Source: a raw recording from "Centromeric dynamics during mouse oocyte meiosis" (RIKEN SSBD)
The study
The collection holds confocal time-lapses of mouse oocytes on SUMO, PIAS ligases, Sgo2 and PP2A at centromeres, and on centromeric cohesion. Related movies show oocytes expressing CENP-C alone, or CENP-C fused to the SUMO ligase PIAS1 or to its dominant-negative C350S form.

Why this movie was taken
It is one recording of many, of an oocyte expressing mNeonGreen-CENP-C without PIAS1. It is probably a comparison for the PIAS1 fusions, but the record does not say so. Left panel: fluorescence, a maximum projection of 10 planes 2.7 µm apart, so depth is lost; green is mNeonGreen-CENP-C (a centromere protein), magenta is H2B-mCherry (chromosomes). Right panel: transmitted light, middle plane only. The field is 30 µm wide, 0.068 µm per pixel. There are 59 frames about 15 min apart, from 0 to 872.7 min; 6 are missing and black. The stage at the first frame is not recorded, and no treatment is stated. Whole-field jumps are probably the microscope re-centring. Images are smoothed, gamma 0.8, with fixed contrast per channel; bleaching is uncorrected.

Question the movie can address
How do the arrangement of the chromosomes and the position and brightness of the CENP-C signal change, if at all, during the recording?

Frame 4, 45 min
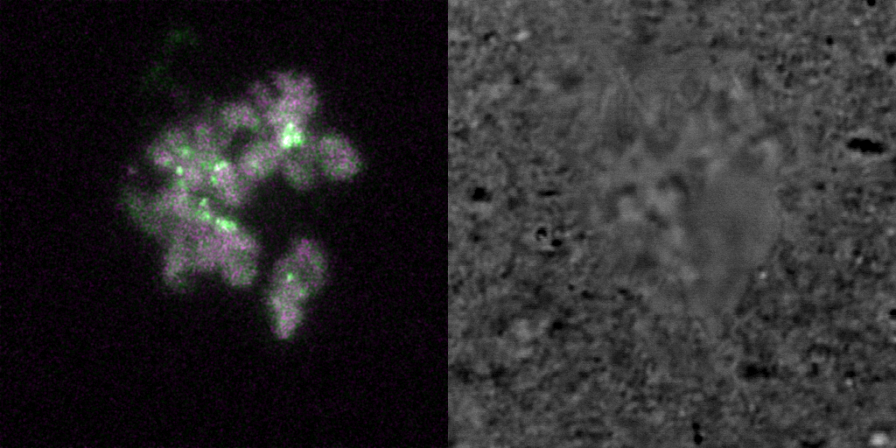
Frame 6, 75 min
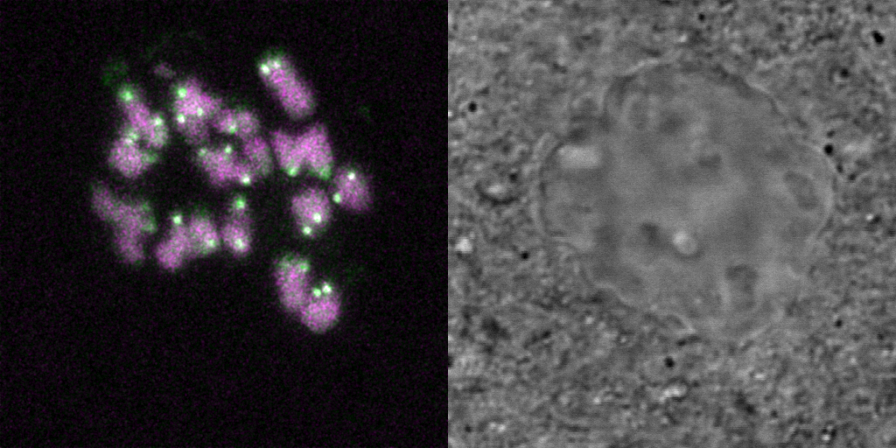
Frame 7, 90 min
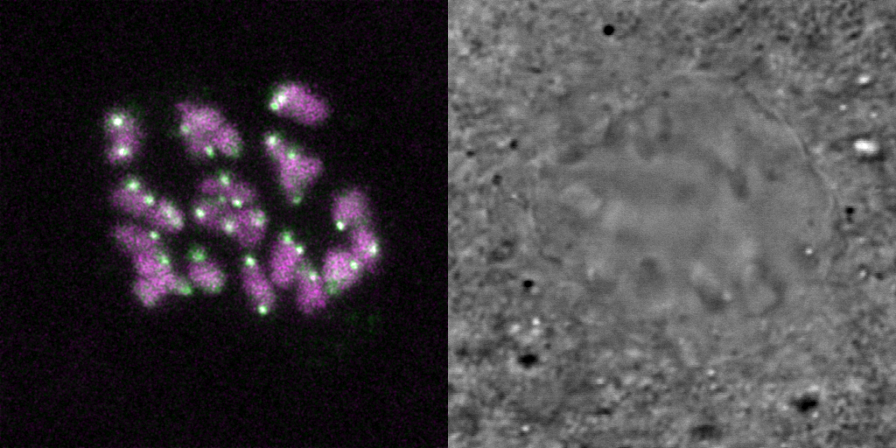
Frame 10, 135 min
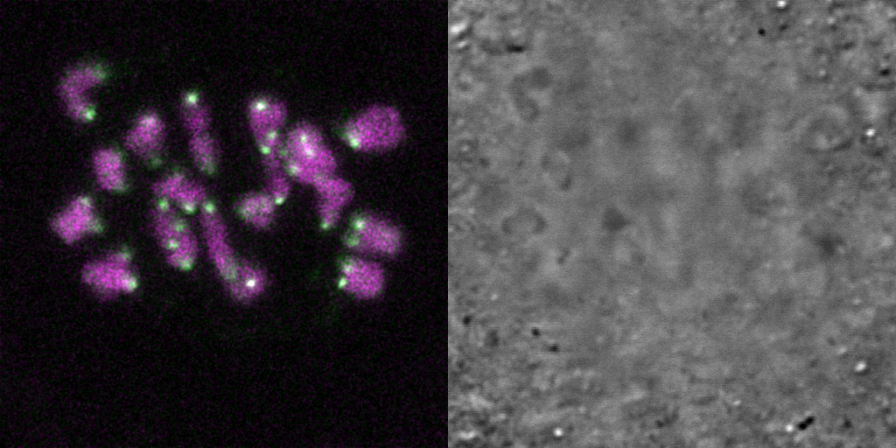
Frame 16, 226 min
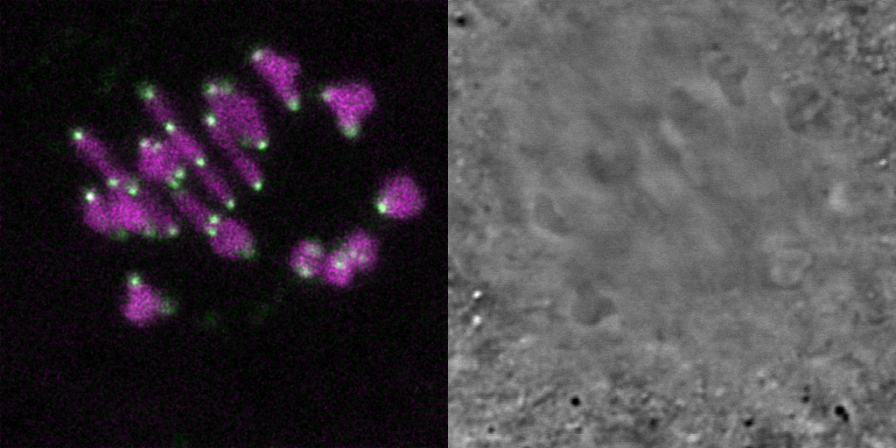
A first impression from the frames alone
CENP-C coats chromosome arms in two separate waves, just after nuclear envelope breakdown and at anaphase/telophase I. The frames show arm CENP-C rising, falling, rising and falling relative to H2B, while centromeric foci change much less. Bleaching or simple mCherry bleed-through would not reverse in this way. The usual picture is a stably centromeric CENP-C. Low CDK1 is an attractive cause at anaphase (inference), but cannot be sufficient: in the intact germinal vesicle, where CDK1 is normally low, the CENP-C pool was nucleoplasmic rather than concentrated on chromatin. A better guess needs two conditions, such as condensed or newly exposed chromosomes plus low or incomplete CDK1 phosphorylation. Overexpression could create the effect.

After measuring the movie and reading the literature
Added CENP-C coats whole egg chromosomes twice
In one dividing mouse egg cell, an added fluorescent copy of a centromere protein spreads over whole chromosomes just after the nucleus opens, fades to the centromeres, and spreads again for about an hour when the chromosomes separate.

What is missing comes first: no movie here perturbs CDK1, shows endogenous CENP-C or carries a free-mNeonGreen control, so the cause is untested. The second wave with CENP-C alone rests on one oocyte, the only CENP-C-only oocyte seen to divide.

CENP-C is usually described as staying at the centromere. In this oocyte the injected mNeonGreen-CENP-C keeps centromeric dots, but it also coats the arms twice. In the intact nucleus its diffuse signal is low and weakly biased to chromatin. By 45 min, after nuclear envelope breakdown, arm green per H2B has risen from 0.2 to 1.0. It decays with a half-time of about an hour to a floor near 0.18. At 497 min, with chromosomes separated, it is 0.56, stays at 0.62-0.69 to 557 min, and is 0.27 one frame later. H2B-matched pixels go from 18-21 to 50-60 and back to 28. The dots change little in the first wave, but lose half or more of their contrast in the second.

Could the projection make this? Blurred light from crowded centromeres is the main worry. But the coat is already there at 497 min, when the chromosomes are spread out, and is gone at 572 min, when the mass is smallest in view.

In the five other oocytes the decay appears in 5 of 5, but a clear rise at breakdown in only 2. PIAS-CENP-C L4 runs against it: it is already on chromatin in the intact nucleus, and its ratio falls. The second wave appears in 2 of 2 that visibly divide, strongly in PIASdn L28 and weakly in PIAS L4; both are PIAS1 fusions. In both, arm green rises as H2B per pixel falls. L4's rise is only as large as a late drift in L1, where no division was seen, though it is abrupt. L9 stays in metaphase with no second wave.

The best reading is that exogenous CENP-C has a chromosome-wide binding mode that opens at anaphase I and closes on entry to meiosis II. RepoMan does this under CDK1 control, and CENP-C can bind DNA without sequence preference. Whether the first wave shares that cause is open; in L28 the fusion was outside the nucleus until breakdown. Overexpression probably makes it visible.

The record has no text on this, and the source paper was not found. The nearest paper injects the same kind of construct into mouse oocytes, with a free mNeonGreen control; the passages read mention only kinetochores. Its videos are the quickest test.

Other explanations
1. Overexpression excess occupying non-specific sites. For: every construct is injected. Against: surplus alone does not reverse, and wave 2 comes after total signal has fallen. As a permissive condition 0.7; as sole cause 0.1.
2. Two unrelated causes: release of a nucleoplasmic or cytoplasmic pool at NEBD, then separate anaphase binding. For: different kinetics; L28 enters from outside the nucleus; L4 is on chromatin before NEBD. Not excluded: 0.4.
3. Compaction. Against: H2B-matched pixels, and green rising while H2B falls at anaphase onset in L28 and L4. It may explain L1's late drift and the main movie's later small rises. As main cause of wave 2: 0.05.
4. Projection or focus: maximum projection of planes 2.7 µm apart, or blurred light from crowded centromeres counted as arm. For: depth is lost, the mass is compact at 512-557 min, and focus contrast falls. Against: at 497 min the chromosomes are spread out and G/H is already 0.56; at 572 min the mass is at its smallest in view and G/H is only 0.27; H2B passes through the same projection. 0.07.
5. Bleed-through, fixed contrast or bleaching. Against: the ratio reverses twice in one movie. 0.03 as main cause; may supply part of the 0.17 floor.
6. The tag, or a generic affinity of proteins for anaphase chromosomes. No free-mNeonGreen control. 0.1.
7. New synthesis during the movie. Against: loss within one frame. 0.05.

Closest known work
Nearest: PMC13679647 (opened). Mouse oocytes injected with mNeonGreen-CENP-C mRNA, H2B-mScarlet, filmed from breakdown to metaphase II, with free mNeonGreen controls. Same cell and kind of construct. The passages read report kinetochore localisation only; its Videos 7-8 could show or refute the coat and were not viewable. Left as new, if its videos and the unread source do not show it: the two timed waves on the arms.
PMC4703885 (opened): RepoMan loads in bulk on chromosomes in early anaphase when CDK1 falls; CDK1 inhibition causes it in prometaphase. Same behaviour with a tested mechanism; other protein, human cells.
PMC10721191 (opened, passages): Drosophila oocyte CENP-C is dynamic in prophase; ectopic CENP-C follows CID overexpression. No two waves.
PMC11879092 (opened, passages): plant and, by citation, human CENP-C bind DNA without sequence preference. No cell-cycle waves.
PMC13021935 (opened, passages): phosphorylation keeps Xenopus M18BP1, which has a CENP-C motif, off CENP-A nucleosomes in metaphase; it calls CENP-C constitutively centromeric.
PMC11494776 (opened, passages): CENP-C-Mis12 and Aurora B; the passages read do not concern arm binding.

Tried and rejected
Bleed-through and compaction as main cause: rejected in the main movie by H2B-matched pixels and pixel slopes; H2B matching was not run in L28 or L4 before the call limit. Saturation: up to 1% of pixels. First background ring failed on the diffuse germinal vesicle (NaN); replaced by a distance ring. Egg versus polar-body asymmetry in wave 2 (L28 0.30 vs 0.19; L4 about 0.10 vs 0.03-0.06): the sets were often at the field edge or at another depth, so not claimed. Conservation of total green between nucleoplasm and chromosomes: maximum projections cannot test it. CENP-C-only replicates as tests of wave 2: L9 does not divide in view; L1 and L10 have large gaps and an unestablished final stage. Peak G/H is not compared between movies, because contrast is set per movie.

